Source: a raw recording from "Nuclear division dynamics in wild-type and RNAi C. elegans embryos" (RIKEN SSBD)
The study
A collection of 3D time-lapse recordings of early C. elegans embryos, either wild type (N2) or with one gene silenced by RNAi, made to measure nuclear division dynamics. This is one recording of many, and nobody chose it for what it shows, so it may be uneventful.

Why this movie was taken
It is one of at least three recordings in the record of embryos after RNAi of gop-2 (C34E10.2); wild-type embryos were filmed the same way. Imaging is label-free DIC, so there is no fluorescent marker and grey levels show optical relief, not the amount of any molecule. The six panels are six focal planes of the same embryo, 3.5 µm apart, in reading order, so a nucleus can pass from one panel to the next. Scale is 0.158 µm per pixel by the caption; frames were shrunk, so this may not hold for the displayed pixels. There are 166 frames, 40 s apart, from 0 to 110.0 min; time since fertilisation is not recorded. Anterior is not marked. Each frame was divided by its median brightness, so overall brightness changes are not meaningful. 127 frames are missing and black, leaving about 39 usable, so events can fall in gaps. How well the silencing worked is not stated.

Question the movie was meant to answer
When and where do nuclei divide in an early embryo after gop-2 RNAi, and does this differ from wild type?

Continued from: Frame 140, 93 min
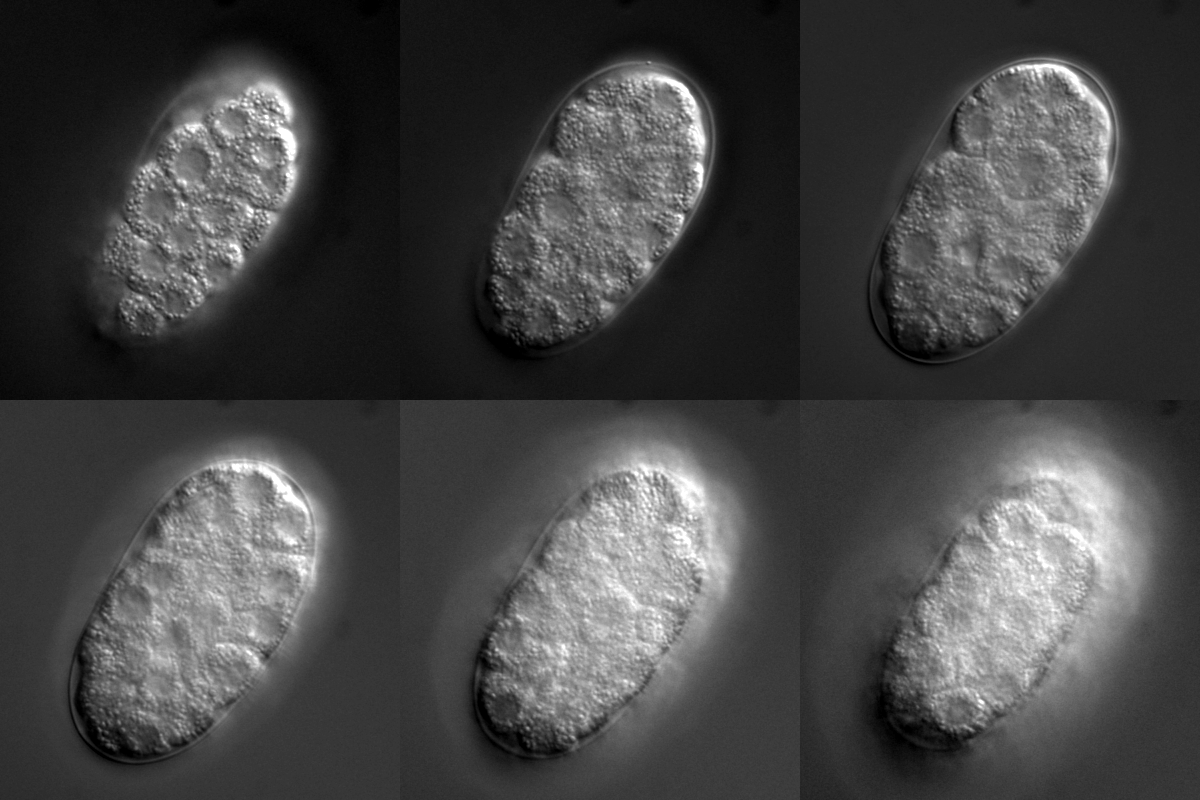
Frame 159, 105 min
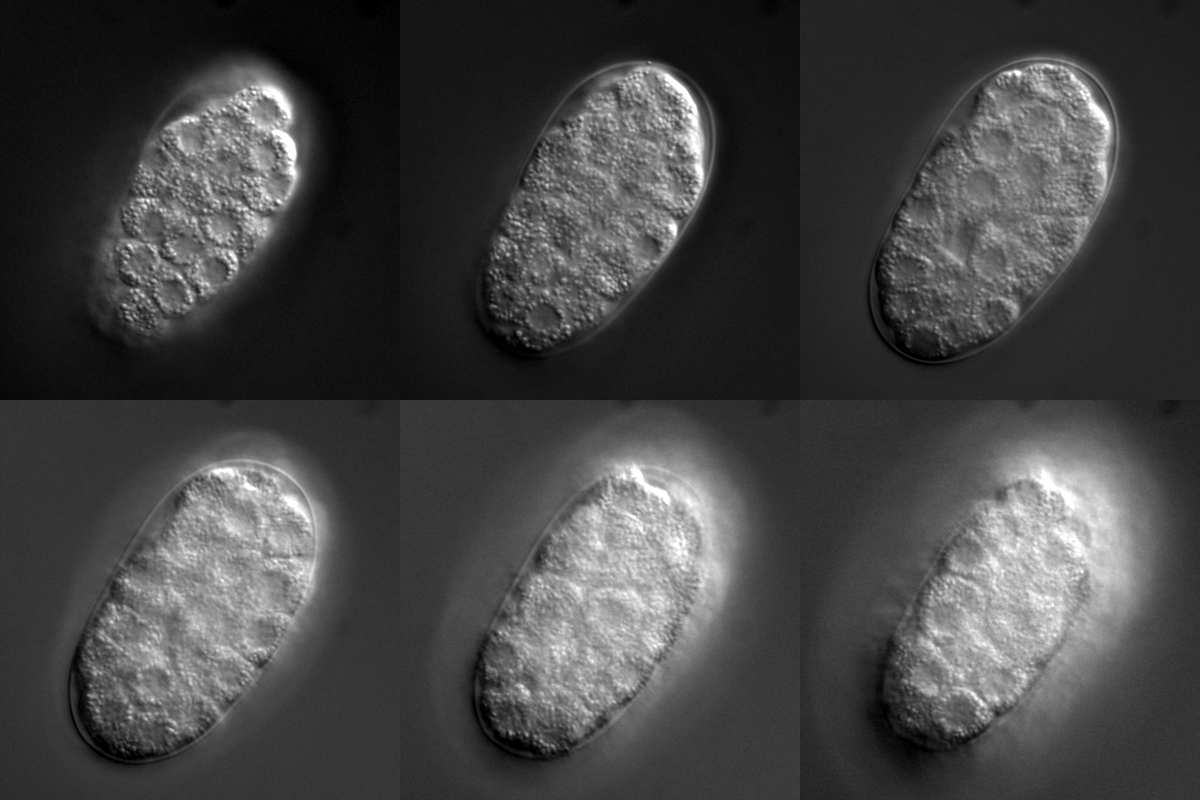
The AB descendants have probably settled into interphase after the AB32 round, while slower, larger cells divide out of step. In the first plane, a cluster of small cells in the anterior half keeps crisp, round nuclei through 103 and 105 min, as does a flank cell in the second plane. No new AB round is evident yet, which fits the lengthening cycle.

The large interior cell with the broad nucleus in the third plane, a possible E daughter, has probably divided. That nucleus loses its crisp boundary by 97 min, and by 103 min two smaller round nuclei lie close together beside its former site. I did not see a spindle or furrow, so neighbouring nuclei moving into this plane remain possible.

The two largest first-plane nuclei, in the presumed MS granddaughters, have also gone, one by 97 min and the other by 103 min, leaving granular cytoplasm. Division about 25 minutes after they formed would fit, though displacement could also explain it; a tip nucleus that drops from the first plane to the second between 103 and 105 min shows that depth shifts do occur. The flank clefts shift and then largely close as cells repack. I still see no gross arrest after gop-2 RNAi.

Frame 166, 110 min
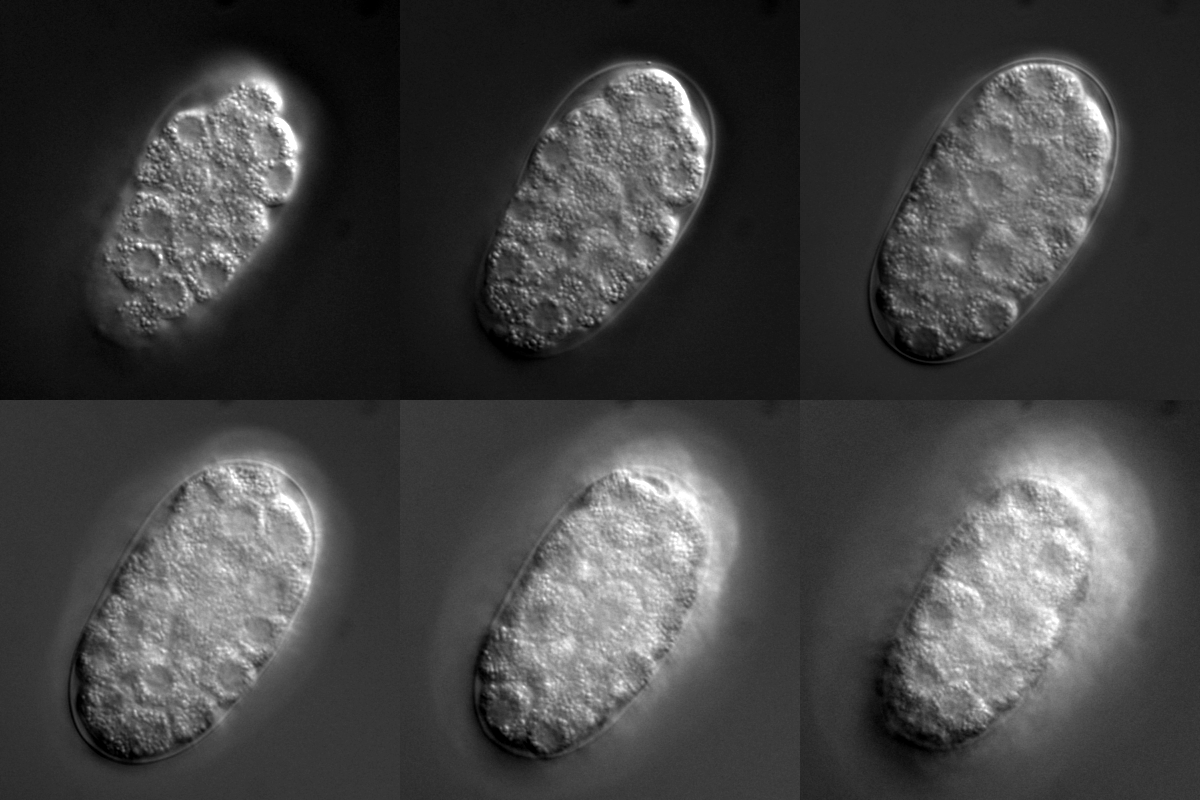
Most visible cells remain between mitoses as the recording ends, with the AB descendants in their lengthened cycle and cells repacking around them. The first-plane cluster still holds several crisp nuclei, and two flank nuclei beside a deepened cleft have become clearer. One nucleus from the middle of the cluster has faded, but a single loss could be mitosis or a depth shift, and no new synchronous AB round is evident.

In the third plane, a large interior nucleus gains a sharp, granule-lined rim by 108 min and keeps it, fitting continued import or movement into focus. A smooth wedge opens beside it, possibly a small intercellular space like the blastocoel known from wild type, though yolk-poor cytoplasm is not excluded. Two end nuclei also sharpen in this plane, while a rounded lobe disappears from the deepest plane after 108 min, so some repositioning is likely.

The paired nuclei seen at 105 min persist, compatible with the suggested division. After gop-2 RNAi, divisions continued without gross arrest, but the gaps leave delays of a few minutes unresolved.

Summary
The early embryo subdivides a fixed volume of cytoplasm through rapid divisions, while inherited polarity and cell contacts give lineages different sizes and cycle lengths. At 0 min the zygote is cleaving unequally; by 6 min AB and smaller P1 each have one re-formed nucleus. By 21 min both have divided into a rhomboid four-cell embryo. The AB daughters lose their nuclei between 24 and 26 min, ahead of EMS and P2. By 31 min they have divided and EMS probably has too; P2 follows by 35 min, probably giving small P3 and larger C. Further AB rounds are probably complete by 44 and 60 min. Between them, the presumed MS and E cells lose their nuclei together between 45 and 48 min. The presumed MS daughters divide at about 66–75 min, and a posterior flank cell and a deep cell, perhaps the C daughters, at about 77–81 min. About half of the nuclei in the outermost plane then vanish between 82 and 85 min, and smaller cells with rebuilt nuclei appear by 93 min. A large interior cell loses its nucleus at about 97 min. From 105 to 110 min most visible cells are between mitoses. Lineage names become less certain after about 50 min.

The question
The movie answers this partly. AB descendants divide in near-synchronous rounds: between 24 and 31 min, by 44 min, between 55 and 60 min, and from about 82 to 93 min. The order AB daughters, EMS, P2, then the next AB round, then MS with E, then MS daughters, matches wild type. The AB–P1 lag falls in the 8–21 min gap. I see no gross arrest or loss of asymmetry. Timed from the first furrow, wild-type embryos filmed the same way lose AB4 nuclei at about 38–40 min (three embryos) and AB8 nuclei at about 54–56 min (two embryos), which fits the gaps here. Superficial AB16 nuclei are lost at about 78–82 min in those two wild types, but at about 82–85 min here and in a second gop-2 RNAi embryo. That could be a delay of a few minutes in the fourth of these rounds, but temperature, viewing side and the small number of embryos could produce it. None of this shows that gop-2 is dispensable, because knockdown strength is unknown.

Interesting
1. Cell rounding may precede nuclear loss. Lobes and clefts deepen at 55 min with nuclei intact, then flatten by 60 min; vague mitotic clearings and clefts recur together at 85 min. A wild-type embryo also shows rounded cells with intact nuclei just before this AB division, so it is probably not an RNAi effect. Cortical tension may rise before envelope breakdown. Confidence is moderate, since neighbours also push. Test: film myosin (NMY-2) and histone markers together, with and without myosin inhibition.

2. The anterior eggshell gap looks wide at 31 min, when the anterior cells are rounded, and narrower by 51–81 min. Spreading cells may fill it. Its width was not reliably measured; rolling or changing cell volume could contribute. Test: measure embryo volume with a membrane marker in wild type and RNAi.

3. Two neighbouring nuclei near the site of the E division stay intact from about 60 to 85 min, while the presumed MS daughters divide. A large interior nucleus nearby then persists to 93 min and is lost by 97 min. This fits the long wild-type cycle of Ea and Ep, 40–42 min against 22–24 min for the MS daughters (PMC4152275), and suggests that this lineage timing survives gop-2 RNAi. Confidence is moderate for the pair and low for the interior cell, because of the 85–93 min gap. Test: trace the lineage with an endoderm reporter (end-1 or end-3) and a membrane marker.

